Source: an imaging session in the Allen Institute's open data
# Most inhibitory neurons of visual cortex quieten while a mouse collects its reward

A mouse at the start of training runs in front of a screen of motionless stripes. Every seven seconds or so the stripes turn, and a drop of water arrives. A new image and a reward together might be expected to rouse the inhibitory neurons of visual cortex. In this mouse they did so for only half a second. Then three quarters of the cells fell below their previous level, and their calcium signal took several seconds to climb back.

The intervals between rewards held a second surprise. The population did not tire of the unchanging picture. Five times as many cells preferred horizontal stripes as vertical ones, and nearly half distinguished two horizontal gratings that should differ only in where their stripes lay. These neurons carried a detailed, lasting description of the screen, on top of a shared level that rose and fell with what the animal was doing.

## The circuit and the experiment

Cortical inhibition comes from several families of neurons. Parvalbumin (PV) cells restrain the cell bodies of excitatory neurons, and somatostatin (SST) cells act on their dendrites. VIP cells mainly inhibit other inhibitory cells. Layer 1, just under the surface, has its own interneurons among the incoming long-range axons. In this 100-day-old male, the calcium indicator jGCaMP8s was targeted to all inhibitory neurons alike, so any family name given to a recorded cell below is a guess.

The recording followed 569 cell bodies in a 400 µm wide column of primary visual cortex, about 9.5 times a second. Its eight planes lay 40 to 320 µm deep, spanning roughly layer 1 to the bottom of layer 2/3. Activity is given as percent above each cell's baseline fluorescence, and differences as percentage points. Cell counts allow for 5% false discoveries.

The session was the 15-minute opening stage of a change-detection task (Garrett et al., 2020, eLife). A static grating turned by 90 degrees 121 times, at intervals of 5.8 to 11.7 s. Water followed 0.14 s later whatever the mouse did. There were two horizontal and two vertical gratings, the members of each pair being 180-degree rotations of one another. The screen images were not available, so "horizontal" and "vertical" follow the usual convention for this task.

The mouse was moving 87% of the time. It did not lick for water until 5 s after the third drop, then settled into a routine. It began to brake 0.15 to 0.2 s after the change, slowed from 14 to 4 cm/s, made its first lick at about 0.56 s, and was running again by 2 s. The first lick came no sooner as the session went on, and the sound of the water valve could have been its cue as easily as the stripes.

## 1. A brief burst gives way to a broad dip

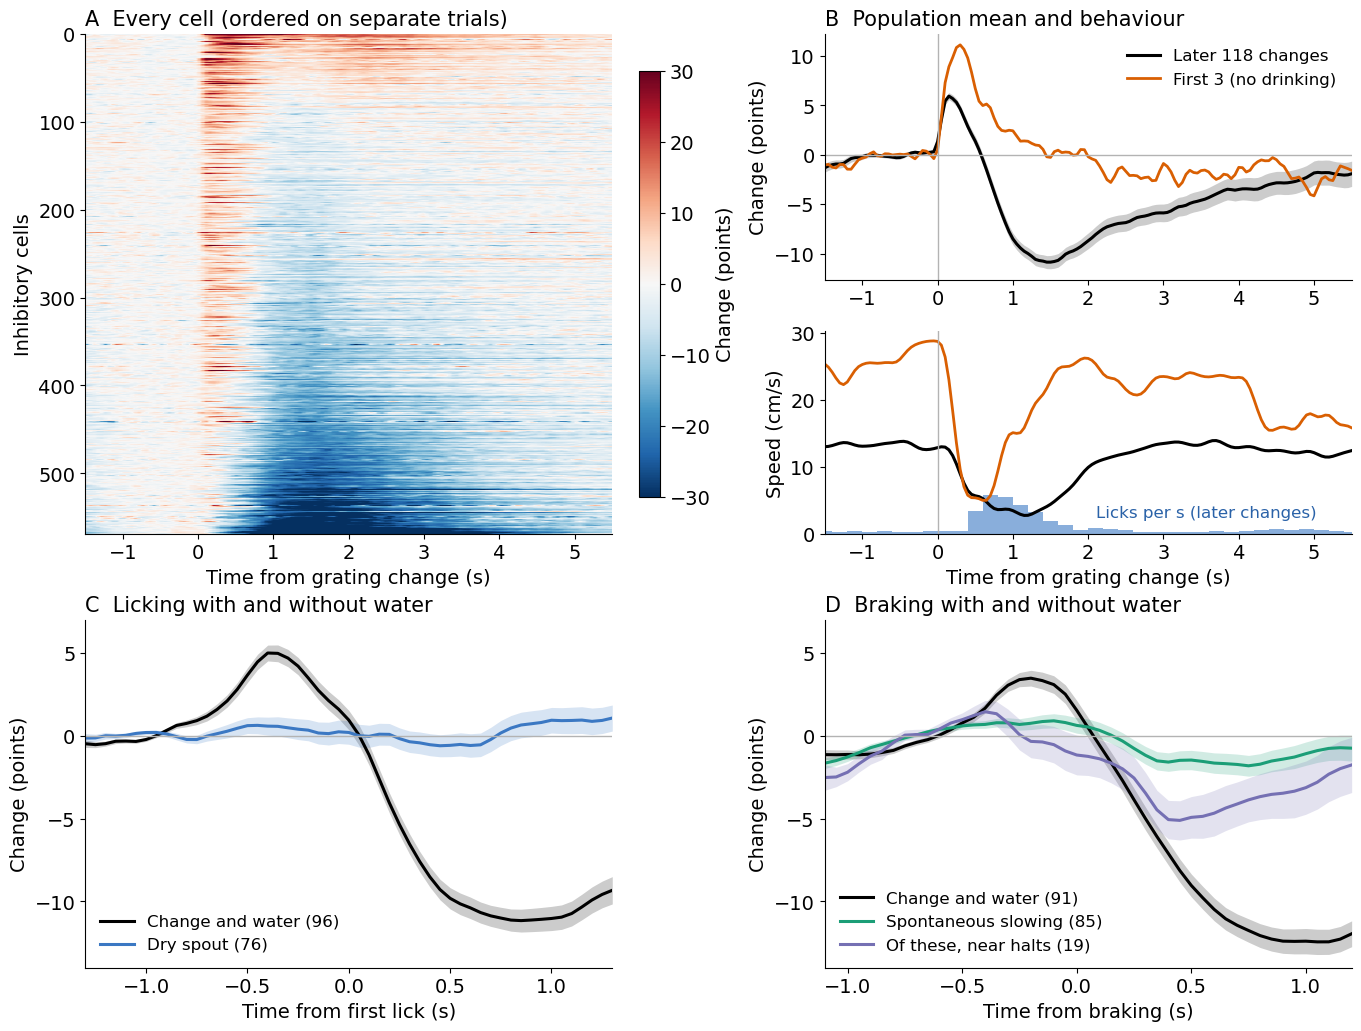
Within 0.1 s of the change, before the water arrived, the population brightened, peaking 6 points above its previous level (A, B; shaded bands are standard errors). By 0.6 s the burst was over, and at 1.5 s activity was nearly 11 points below where it began. Between 1 and 2 s, 423 cells (74%) were suppressed and only 46 (8%) were raised. Sixteen of those 46 lay in the shallowest plane, where they made up a quarter of the cells.

The dip appeared on 111 of 121 trials and at every depth. It averaged 7 points after turns to horizontal and 12 after turns to vertical. Spiking inferred from the calcium signal fell by roughly two thirds, reached its minimum near 0.85 s and had largely recovered by 2.5 s. The dip was present whether the glow of surrounding fibres, the neuropil, was left in or fully subtracted. The neuropil itself dimmed around every cell, which argues against the brain simply shifting out of focus.

Turning stripes may not be enough to cause it. After the first three changes the mouse braked sharply but did not drink, and activity at 1 to 2 s averaged 0.6 points above its earlier level, against 10 below on later trials. But the mouse was also back at 22 cm/s by then, against 5 later, so these three trials, also the most novel, do not separate drinking from stopping. Of three later changes that drew no prompt lick, one still brought a full dip.

Brief licking was not enough. Bouts at the dry spout changed activity by less than half a point, after allowing for the usual climb between rewards, whereas rewarded bouts lowered it by 11 (C). Dry bouts were shorter, however, at about two licks against nearly six. Among rewarded trials, more licks went with a deeper dip (correlation 0.37).

The dip is unexpected, because reward activates most VIP cells across the cortex during early learning of an auditory task (Szadai et al., 2022, eLife). Such a response could hide in the first burst here, or among the 46 raised cells. It did not dominate the inhibitory population.

## 2. Stopping probably explains part of the dip

The mouse stood still for more than three seconds on just five occasions. In those pauses 97% of cells were less active than during running, and the population fell from 18% above baseline to 2% below. The cells that lost most in stillness were also those that dipped most after reward (correlation 0.61), which points to a shared input.

Stopping does not obviously explain the whole dip. Ordinary slowdowns between rewards lowered activity by only 1.2 points. The 19 that came closest to a halt lowered it by about 4 points, against about 12 for braking at reward (D above). The effects of running and licking seen between rewards predict about a third of the dip. That share rises to three quarters if the drinking pauses are included in the estimate, although movement then also stands in for the water. Nor was the dip tightly tied to tasting water: when the first lick came 0.27 s later, the fall came only about 0.1 s later.

Running is known to raise the activity of VIP, SST and PV cells during visual stimulation (Pakan et al., 2016, eLife). Acetylcholine from the basal forebrain excites VIP and layer 1 cells (Alitto and Dan, 2013, Frontiers in Systems Neuroscience). A reasonable guess is that turning from running to drinking briefly withdraws this kind of drive. Excitatory neurons were not recorded, so the dip could either release them from inhibition or merely mirror a fall in their own firing.

## 3. The visual burst is strongest in the deeper cells

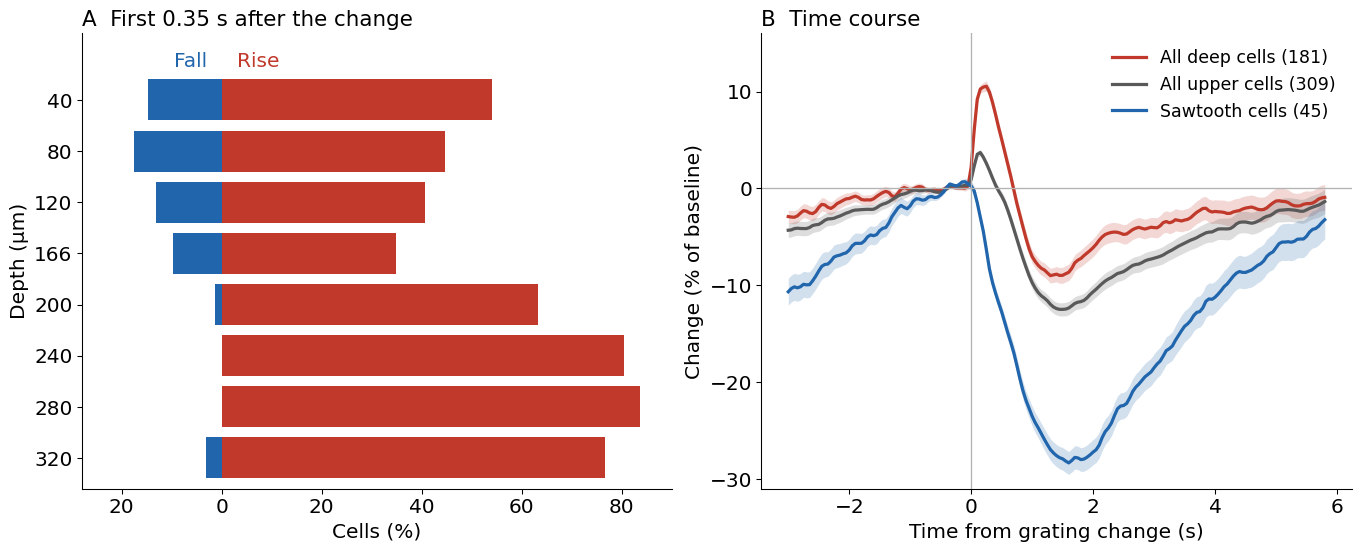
In the first 0.35 s after a change, 327 cells (57%) rose. At depths of 240 to 320 µm, 80% did so, and the average cell gained 9.9 points. At 40 to 166 µm, 43% did so, and the average gain was 2.7 points. The plane at 200 µm lay in between.

Deep cells sit in brighter neuropil, which also responded strongly, so contamination is a real rival. But the contrast survived full subtraction of the neuropil (61% against 28%). It was even sharper among the cells that stood out most clearly from their surroundings (81% against 25%).

The likely cause is the route by which vision enters the cortex. Input from the thalamus arrives mainly in layer 4 and ascends, and fast PV cells, which are absent from layer 1, follow that excitation closely. The deeper cells would thus supply prompt inhibition whenever the image changes.

## 4. Some superficial cells fall at once and then climb

Forty-five cells (8%), at one end of a continuous range of responses, showed no burst and instead fell immediately. Forty-two of them lay at 166 µm or above, where they formed 14% of the population, compared with 1% of the deep cells. Their activity traced a sawtooth (B above). It was already falling 0.10 to 0.15 s after the change, about when the valve opened and well before the mouse licked. It bottomed out 28 points down at about 1.6 s and then rose for the rest of the interval, under either orientation. Cells picked out on half of the trials all fell again on the other half.

The early fall was nearly as large when the mouse did not brake, and it came too soon to be a consequence of drinking. The dip thus seems to have two parts: a fast one triggered by the change or the valve, and a slower, broader one that accompanies the pause to drink. The fast part was missing on the first three changes, and it shows clearly only after the rising neuropil signal is removed. The later trough is plain without that subtraction.

These cells resemble VIP cells in trained mice, which ramp up between familiar images and are suppressed when an image appears (Garrett et al., 2020). Their depth fits VIP or layer 1 cells, and inhibition from the bursting cells could cut them off. If the resemblance holds, such ramps need little training. They need not signal expectation, though. Inferred spiking had mostly recovered by 3 s, and recovery from suppression, seen through a slow calcium signal, would give much the same shape.

## 5. Horizontal stripes keep the population active without fatigue

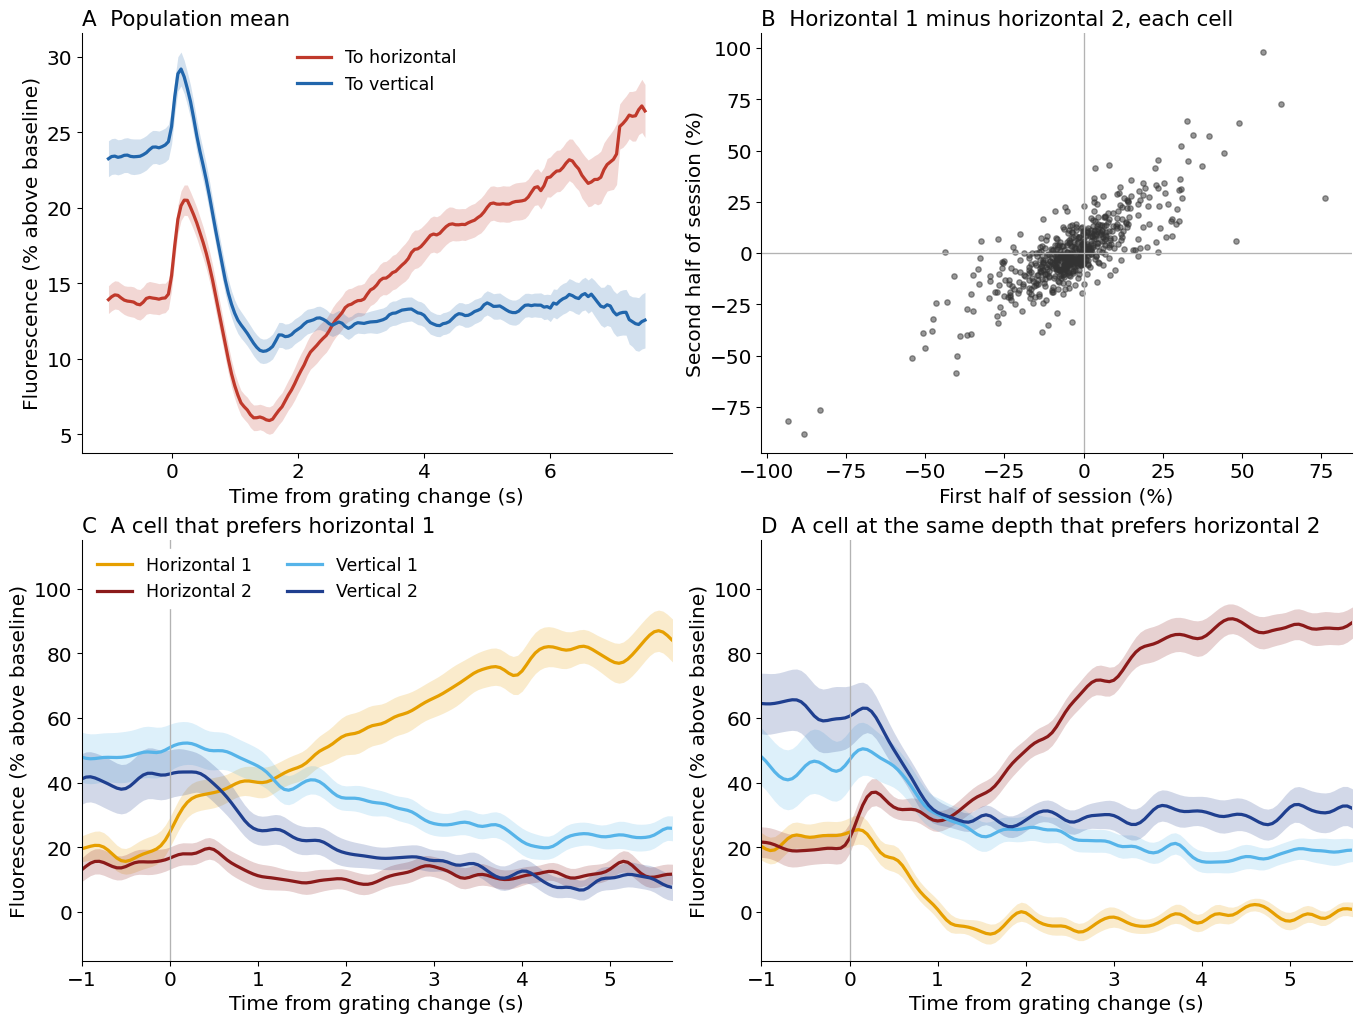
Between 3.5 and 5.7 s after a change, with the mouse running again, 309 cells (54%) were more active under horizontal stripes and 60 (11%) under vertical ones. The population stood at 19% above baseline for horizontal and 13% for vertical. The bias held at every depth and in the neuropil. Running worked against it, since the mouse was a little slower under horizontal stripes (11.6 against 13.7 cm/s).

Once the burst and dip had passed, the population's response to a motionless image did not fade. Under horizontal stripes, fluorescence rose from 14% at about 3 s to 20% at about 5 s, and it kept rising in the longest intervals. Under vertical stripes the population stayed near 13% (A). A general anticipation of water would not depend on orientation in this way. Slow build-up of calcium after the dip probably explains much of the rise, because inferred spiking grew by only a tenth over the same span, which was not statistically reliable. The safe conclusion is that these cells kept firing, with no net adaptation over these seconds, for as long as the picture remained. Some interneurons are known to become more responsive during a prolonged stimulus (Heintz et al., 2022, Nature Communications), and they may contribute.

Mouse visual cortex is known to over-represent horizontal and vertical edges. Interneurons that pool many excitatory neighbours would inherit any local imbalance between the two, and would all lean the same way. With only these four gratings, however, the bias might instead reflect where the stripes happened to fall on this small patch of the visual map.

## 6. Many cells appear to signal where the stripes lie

Rotating a grating by 180 degrees preserves its orientation and can only shift its light and dark bars. Cells that pool over many positions should barely notice. Yet 265 cells (47%) distinguished the two horizontal gratings, by a median of 16 points, after allowing for running, elapsed time and the preceding grating. Shuffled trials typically gave none. Of these cells, 106 preferred one version and 159 the other. Panels C and D show two strong examples from the same plane, each largely indifferent to the other's favourite.

Opposite preferences rule out a common cause such as stray screen light or general arousal. The neuropil favoured the second version almost everywhere, so the 106 cells ran against their surroundings. The two kinds were largely intermingled. A weak gradient across the column, clearest in the deepest plane, accounted for about 3% of the variation in preference.

On held-out trials, the population identified which horizontal grating was present with 86% accuracy about a quarter of a second after the change, and with 98% accuracy late in the interval. It identified all four gratings with 96% accuracy. The picture mattered more than movement to a typical cell: grating identity uniquely explained 9% of its variance, and running 6%. In the population average, where opposite preferences cancel, the order reversed, at 13% and 26%.

The vertical pair was less distinct. Only 115 cells (20%) told them apart, most leaning the same way as the neuropil, and accuracy was 86%. Even cells that preferred vertical stripes separated the horizontal pair more often than the vertical pair (42% against 12%).

Probably each cell receives unequal input from light-driven and dark-driven pathways at its own spot in the visual field. The asymmetry between pairs might come from the eyes. Head-fixed mice make mainly horizontal saccades (Zahler et al., 2021, eLife), which would move vertical stripes across a receptive field while leaving horizontal stripes in place. This remains a guess. Eye position was not available, and the idea predicts more variable responses to vertical gratings, which were not seen.

## 7. About a dozen cells are held down for the entire task

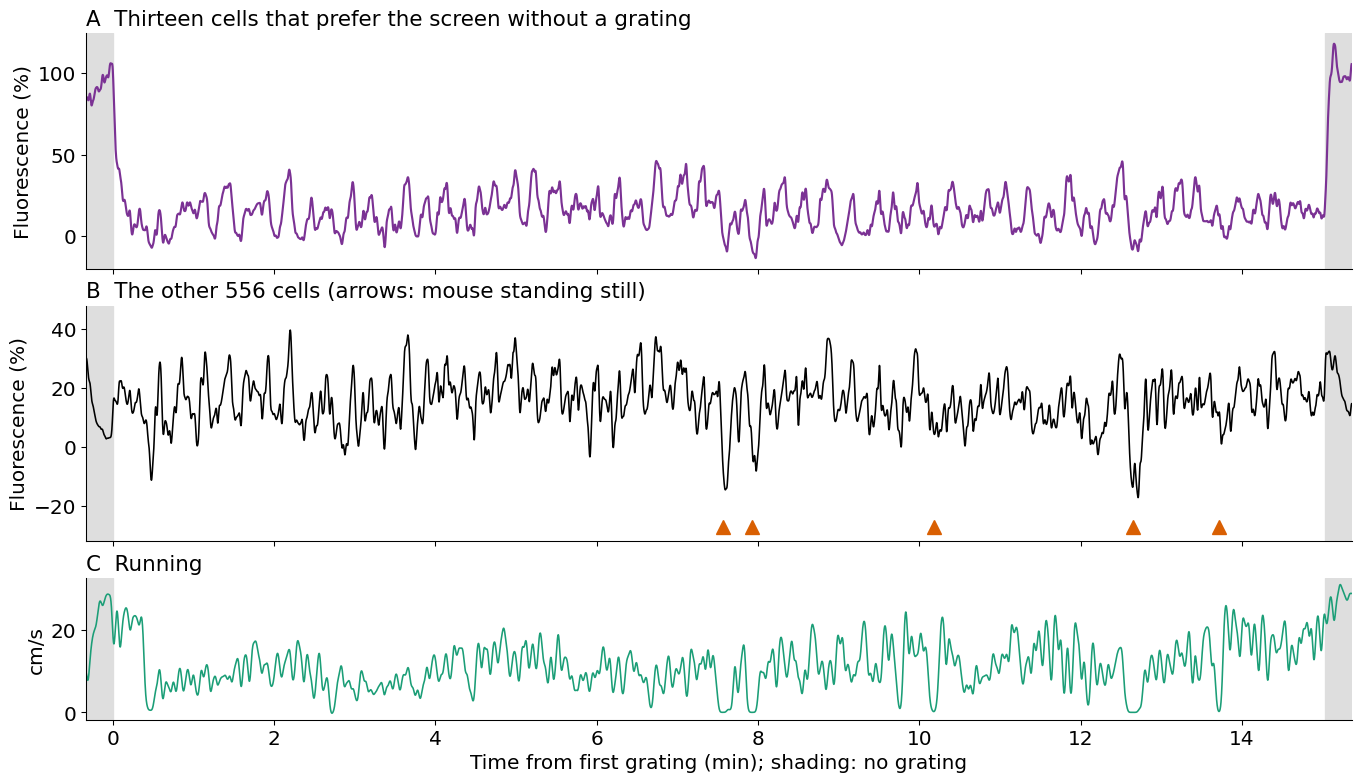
The recording included 20 s without a grating at each end, presumably a blank screen. Thirteen cells (2%) were more active during ten seconds of each period than in any ten-second stretch of the task; the count runs from 9 to 16 with the stretches compared. They stood about 100% above baseline before the first grating, averaged 15% for the next quarter of an hour, and returned to about 100% within seconds of the grating's removal (A). The rest of the population rose only briefly when the grating vanished (B).

The mouse ran fast in both blank periods, at about 28 cm/s (C). But when it ran almost as fast in front of a grating, these cells reached only 9%. The stripes themselves seem to suppress them, and the suppression did not wear off.

VIP cells are known to be suppressed by high-contrast gratings, with SST cells showing the complementary preference (Millman et al., 2020, eLife). Steady inhibition from grating-driven cells is therefore a plausible mechanism. None of the thirteen was a sawtooth cell, though chance would give an overlap of only one. They lay deeper, at a median of 240 µm, and twelve gave a brief burst at each change. Two behaviours that are both associated with VIP cells may thus belong to separate neurons. Twelve of the thirteen also preferred horizontal stripes, but across the population a liking for the blank screen did not predict a liking for horizontal (correlation 0.03). The horizontal bias is not simply a weaker suppression of blank-preferring cells.

## 8. Preferences hold steady, and almost no cell is left out

Each cell's orientation preference was much the same in the two halves of the session (correlation across cells 0.84). Of 270 cells selective in the first half, 269 leaned the same way in the second. Preference within the horizontal pair was nearly as stable (0.82, panel B of the stripes figure), and within the vertical pair less so (0.62). The activity patterns of the first half identified 93% of gratings in the second. This steadiness suggests established wiring more than anything learned that morning.

The burst did not habituate steadily. It was large on the first three changes, at 9.7 points, and then smaller. Thereafter it grew, from 4.2 to 5.0 to 6.1 points across thirds of the session, even allowing for the mouse's increasing speed (p = 0.007). The dip meanwhile shrank from 11.0 to 8.7 points (p = 0.002, allowing for speed and orientation), partly because activity started from a lower level. Both shifts could be early effects of pairing the change with water, or a slow drift in arousal.

Only 15 cells showed neither a rise nor a fall after the change, and 14 of those distinguished between gratings. That leaves one cell in 569 that responded to nothing tested, or six with the neuropil fully subtracted. Silent cells are harder to detect, and many responses may reflect behaviour more than vision, but among visible interneurons participation was nearly universal.

## What this session leaves open

All of this comes from one column in one mouse. Every change was rewarded, and almost every reward brought braking and licking, so their contributions can be only partly separated. Changes without water, and water without changes, would help settle what causes the dip. The question matters for learning, because inhibition gates plasticity. Here the cells that supply it quietened about a second after the very event that the mouse would later have to detect.

